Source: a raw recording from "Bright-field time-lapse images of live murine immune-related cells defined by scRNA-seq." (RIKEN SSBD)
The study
The depositors filmed single live mouse cells, then isolated them with an automated cell picker and profiled them by single-cell RNA sequencing, which gave each cell its type. One set covers three cell lines (T cell, leukemia, hematopoietic progenitor), apparently imaged as a mixture (inferred from the file name); another covers primary blood cells.

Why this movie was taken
It is one of many recordings pairing a cell's appearance over time with its sequenced type, and was not chosen for any event. The target was assigned to the hematopoietic progenitor line. Greyscale transmitted light, 20x objective, one focal plane; there is no reporter, and brightness depends on optics and focus. 30 frames, 1 min apart, 0 to 29 min. The field is a 32 x 32 µm crop, enlarged 4x (0.08 µm per pixel as shown; original 0.32 µm), with fixed contrast and no averaging. The crop seems re-centred on the target each frame (inferred), so travel cannot be measured and surroundings may shift. The target is not marked; any other cell in view is of unknown type. No treatment or stimulus is recorded; medium, temperature and substrate are unknown.

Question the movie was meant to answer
What do the shape, outline and internal texture of a cell of this type look like in bright field, and do they change over about half an hour?

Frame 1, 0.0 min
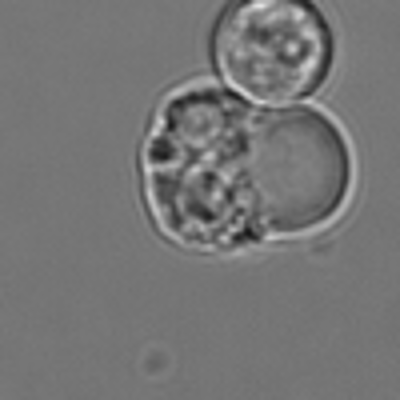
Hematopoietic progenitors are non-adherent, proliferating blood-forming cells. A healthy one is usually a near-sphere: a thin contractile actin cortex holds the membrane against internal pressure, and a large nucleus fills much of a narrow rim of cytoplasm. Without a label, contrast comes from refractive index, so organelles, vesicles and chromatin give texture, while organelle-free fluid looks smooth. The recording asks whether this shape and texture hold over half an hour.

The probable target, the two-lobed cell nearest the centre, is already far from that resting form. Its contents are packed into a coarse, granular body with rounded compartments, perhaps vacuoles or condensed nuclear pieces. A smooth lobe roughly 10 µm across bulges from one side, apparently without organelles but with a sharp, continuous edge. The simplest reading is a giant bleb, where membrane has detached from the cortex and filled with fluid cytosol. Such ballooning is known from injured or dying cells, so this cell is probably stressed, but one frame cannot establish death. A swollen vacuole, or a separate ghost-like cell pressed against the body, could look similar.

A round neighbour about 9 µm wide, of unknown type, touches the target; its compact outline and finely textured interior suggest it is more intact.

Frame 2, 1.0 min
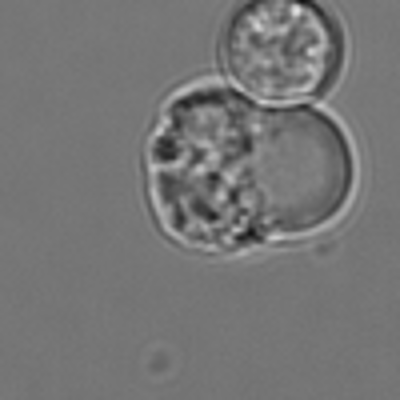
The target holds its two-part form through this minute: the smooth lobe keeps its width and sharp edge, and the granular body keeps its main dark patches in place. In other cells, a healthy bleb expands for about 10 to 30 s and is then pulled back over one to two minutes as an actin cortex re-forms inside it and contracts (PMC4632591). This lobe shows no start of retraction. One interval cannot exclude a slow bleb, but stability fits a stalled bleb without a contractile cortex, or a fluid vacuole. Crowding, residual cytoskeleton or a membrane probably keeps most organelles out of it. A small dark spot shows at the lobe's margin beneath the neighbour, but it lies too close to the optical edge of both cells to be followed as a moving particle.

The neighbour stays round and in contact, while its interior pattern is largely replaced and its rim doubles. Focus is unlikely to explain this, because the target's texture and an out-of-focus particle in the medium barely change over the same minute. The neighbour is therefore probably moving its organelles, rolling against the target, or both.

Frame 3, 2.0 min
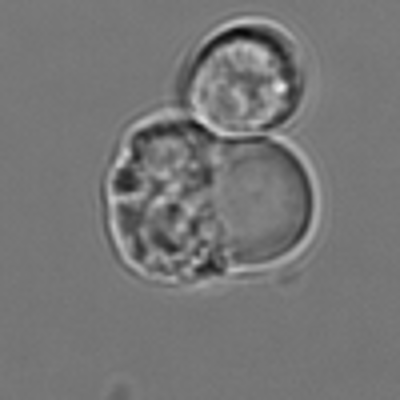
The neighbour has pushed up a smooth cap about 1 µm deep on its free side, while its granular contents crowd toward the contact with the target. In other white blood cells, such organelle-free margins form when the membrane lifts as a low bleb or when branched actin excludes organelles, so this is probably an early sign of an active surface; tilting of the cell could exaggerate it. The neighbour stays attached, and its interior pattern is again mostly new, too changed for single granules to be followed with confidence.

The target's architecture holds for a second minute: the lobe keeps its width and smooth edge, and the granular body's main dark patches keep their spacing. The lobe has now lasted, without retracting, about as long as a typical healthy bleb's whole cycle, which strengthens the stalled-bleb or fluid-vacuole reading without separating the two. The persistent pattern suggests the organelles are packed or held by residual cytoskeleton. A rounded compartment about 4 µm across stands out among them; it could be a vacuole or a nuclear fragment. No organelle can be resolved inside the lobe, which is uniform apart from faint optical rings along its edge.

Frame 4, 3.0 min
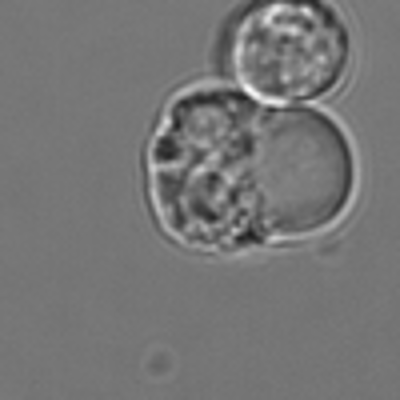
The target's organelles stay effectively locked in place while the neighbour's contents rearrange. The granular body keeps both rounded compartments and the dark patches around them in nearly the same arrangement, and the lobe keeps its width and smooth edge. In other recorded cells of this progenitor line, the internal pattern is largely replaced every minute, through organelle movement, rolling or both, so this stillness is unusual for the line. In Jurkat T cells, depleting ATP lowers intracellular diffusion (PMC7514293), so low energy or motor activity could explain it. Tight packing of the organelles could too.

The neighbour stays round and attached, but a new coarse pattern fills its interior and its smooth margin now lies on a different side. It is probably rolling against the target, moving its organelles, or both. Both cells and a separate particle in the medium shift together, so this displacement is not evidence of migration.

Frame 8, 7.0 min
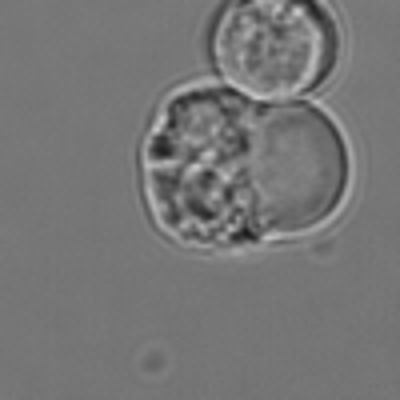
The target remains mechanically quiet: over four minutes it neither retracts its smooth lobe nor visibly redistributes its packed organelles. The rounded compartments and dark patches keep their spacing, and the lobe keeps its width and sharp edge. A lobe that has now lasted seven minutes is hard to fit to a normal bleb cycle, so a stalled bleb or fluid vacuole remains the best reading. The lobe's face is flattened where the neighbour rests on it at 4 to 5 min, so its envelope is probably soft. It does not rupture under that contact, though this doesn't show that the cell is viable.

The neighbour is more dynamic. It shifts more than 1 µm along the target, furthest out over the lobe at 5 min, and is back nearer the cleft between lobe and body by 7 min. Its smooth margin is broad on one side at 3 min and on the opposite side at 7 min. The outline turns angular around 5 min, then rounds again, so passive rolling alone looks insufficient. Probably its actomyosin cortex is reshaping organelle-poor peripheral cytoplasm, although tilting or focus could exaggerate the margin.

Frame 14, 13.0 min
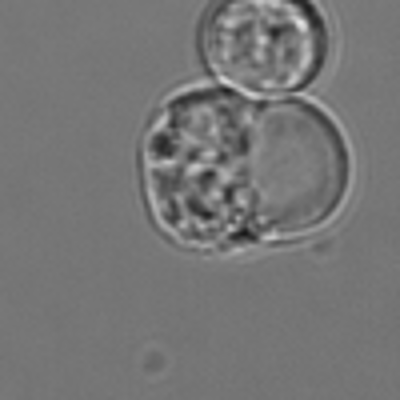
The neighbour keeps remodelling its surface while the target beside it stays mechanically quiet. Its outline is angular at 9 min with a thick, smooth bulge on one shoulder, and small knobs about 1 µm across stand out from its free margin at 10 and 11 min. By 12 min they are gone, leaving a slightly angular outline with a broad smooth edge, and by 13 min the cell is nearly round again. Protrusions that vanish within a minute or two suggest small blebs or ruffles, withdrawn as the actin cortex rebuilds and contracts, though one focal plane cannot tell these apart. This strengthens the case for an active cortex over passive rolling.

That activity makes the neighbour a useful comparison: in the same medium and at the same temperature, the target's lobe keeps its width after 13 min, so its stillness probably comes from that cell's own state. Its main dark patches also stay within about 0.3 µm of where they began. At 13 min its compartments look softer and the notch on the granular flank is less crisp. An out-of-focus particle in the medium looks unchanged, so this may be a slight change in the target itself rather than a shift of the focal plane. The two cells stay in contact.

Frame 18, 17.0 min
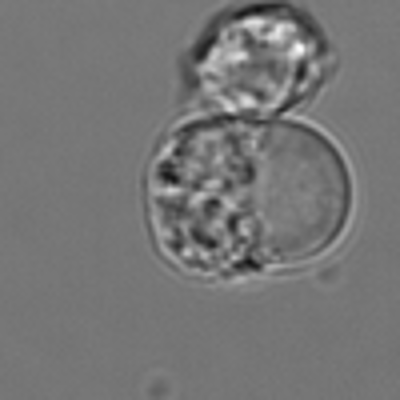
The target changes shape for the first time: the cleft between its lobe and granular body, where the neighbour rests, fills out into a smooth arch. The border there moves outward by about 0.7 µm from 13 to 17 min, much of it by 14, and small bright granules become visible beneath it. Lobe and body therefore probably share one surface that is relaxing toward a rounder form under membrane tension, with slight swelling or rolling as alternatives. The lobe keeps its width, and the deeper dark patches keep nearly the same arrangement, so the envelope moves much more than the organelles.

In the same minutes the neighbour shifts almost 1 µm off the lobe to sit over that junction. Its shift may have let a dented surface recover, or the rising surface may have moved it; the movie cannot give the order. The neighbour also goes from nearly round at 14 min to slightly squared at 15, oblique and elongated at 16, and strongly angular at 17, with thin, blurred flares on two opposite sides and a taper toward the contact. In other white blood cells, branched actin pushes out such sheets or ruffles while myosin contracts the cortex elsewhere, so it is probably extending several weak fronts without one dominant direction. Small blebs remain possible.

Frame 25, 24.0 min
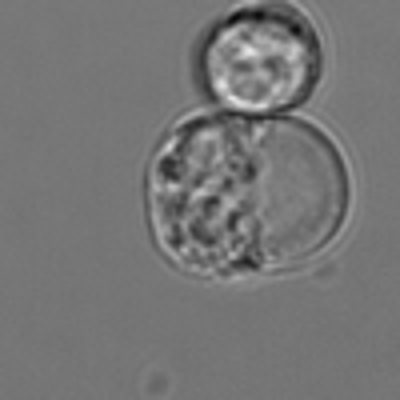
The neighbour passes from angular and flared to a smooth sphere, then begins to lose that symmetry again. Its rim contrast strengthens sharply by 18 min, while the outline is still angular, and a cluster of knobs remains on one flank at 19. It is nearly round at 20 and a smooth sphere from 21 to 23. The target's rim shows no matching jump, so the neighbour itself has probably changed height; because the strong rim precedes the rounding, the cell may first have lifted or tilted on the target's curved side. Myosin tension spread evenly around the cortex would then produce the sphere. Its interior keeps rearranging during this phase, so the cell rounds without falling still. By 24 min the strong rim has faded and an organelle-poor margin bulges on the side away from the target, suggesting renewed protrusion or a low bleb. Mitotic rounding usually lasts longer, so a brief contractile episode fits better.

The target's arch beneath the neighbour moves out a further 0.4 µm or so by 20 min, then roughly holds. The lobe keeps its width and its organelles barely move, so the surface has largely finished relaxing without retraction, rupture or recovery.

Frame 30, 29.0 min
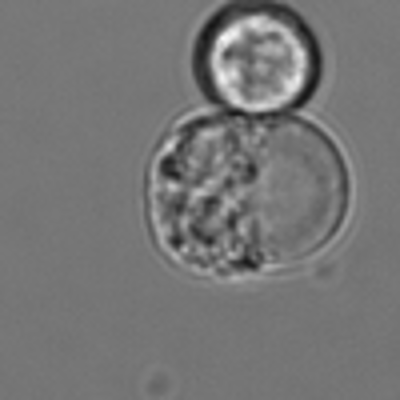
The neighbour has gone through another round of protrusion and retraction. By 26 min it is irregular, with blurred flares on two sides, and by 27 min it is angular with a blunt projection on one flank. At 28 min it is nearly round again, and at 29 min it is almost a sphere with a strong rim. Rounding within about a minute fits fast actomyosin contraction. Its recurrence after the 21 to 23 min episode supports repeated switching between protrusion and cortical tension, and further weakens mitotic rounding.

The target ends with the same two-part organisation but a rounder envelope. The lobe keeps its width, the arch that replaced the cleft holds its place, and the main dark patches have each drifted by less than 1 µm since the start. Small granules near the contact flicker with little net movement, perhaps from local jostling or focus. Half an hour without retraction or rupture, and with almost no organelle traffic, points to a low-activity cell whose surface relaxed slowly, with bleb and vacuole still unresolved. If this was the cell sequenced, it probably still held usable RNA when picked, which argues against complete lysis but doesn't show health.

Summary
The probable target, a cell about 16 µm long, keeps its packed organelles on one side and a smooth, organelle-poor lobe on the other from 0 to 29 min. The lobe neither retracts nor ruptures. Its persistence argues against a normal bleb, which is usually pulled back within one to two minutes (PMC4632591). A stalled bleb or large fluid vacuole is more likely.

The target's organelles are almost still, with the main dark patches drifting by less than 1 µm in half an hour. Its surface does change. Mainly between 13 and 20 min, the cleft between lobe and body fills out by about 1 µm, and the notched outline relaxes toward a single oval that persists to 29 min. The cell shortens by about 0.4 µm along its long axis, so this looks more like rounding than simple swelling, though rotation could contribute. The kymograph's abrupt jumps fit crop re-centring rather than organelle movement.

The neighbour, of unknown type, is much more active. It slides about 3 µm along the target, from over the lobe at 5 min to over the cleft by about 14 min. It shows a smooth cap at 2 min, knobs at 10 to 11, flares at 17, rounding at 21 to 23, renewed protrusion at 26 to 27, and rounding again by 29. Actin-driven protrusion alternating with myosin contraction probably explains this. The cells remain touching.

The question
The movie answers partly. The probable target has a two-lobed outline, a coarse granular body with rounded compartments, and a smooth lobe. This architecture persists throughout, and the texture changes only slowly. An out-of-focus particle in the medium keeps its contrast, so a steady focus drift is not the obvious cause. The outline does change, from cleft and notched to a smoother oval.

This cell should not stand for healthy hematopoietic progenitors. In three other recordings of the same line, the sampled frames show no such lobe, and the internal pattern is largely replaced each minute while the outline shifts. The target is therefore atypical and probably stressed, or possibly dying. It is unmarked, and appearance alone cannot confirm its type. The livelier neighbour cannot be used to answer for the progenitor line.

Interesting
1. The target maintains a lobe about 10 µm across for 29 min beside nearly motionless organelles. This could be a bleb without a contractile cortex or a swollen vacuole. I am confident of its persistence and of the stillness, but not of their cause. Membrane and F-actin dyes, an endolysosomal marker and z-stacks would separate the origins; viability and ATP reporters would test whether the cell is running down.

2. The target's cleft fills out, mainly from 13 to 20 min, while its contents stay packed. Lobe and body probably share one envelope that is relaxing, which weakens the separate-ghost-cell reading. The shape change is clear, but its cause is not, because rolling or slight swelling could mimic it. Three-dimensional volume imaging under controlled osmolarity would test it.

3. The neighbour leaves the lobe for the junction in the same minutes that the cleft fills out. Its shift may release a dented surface, or the rising surface may move it. The timing is clear to about a minute, but the order is not. Faster imaging of isolated and paired cells, with an F-actin reporter and myosin or adhesion inhibitors, would test this and whether its repeated protrusion and rounding is intrinsic; sequencing both would identify the partner.

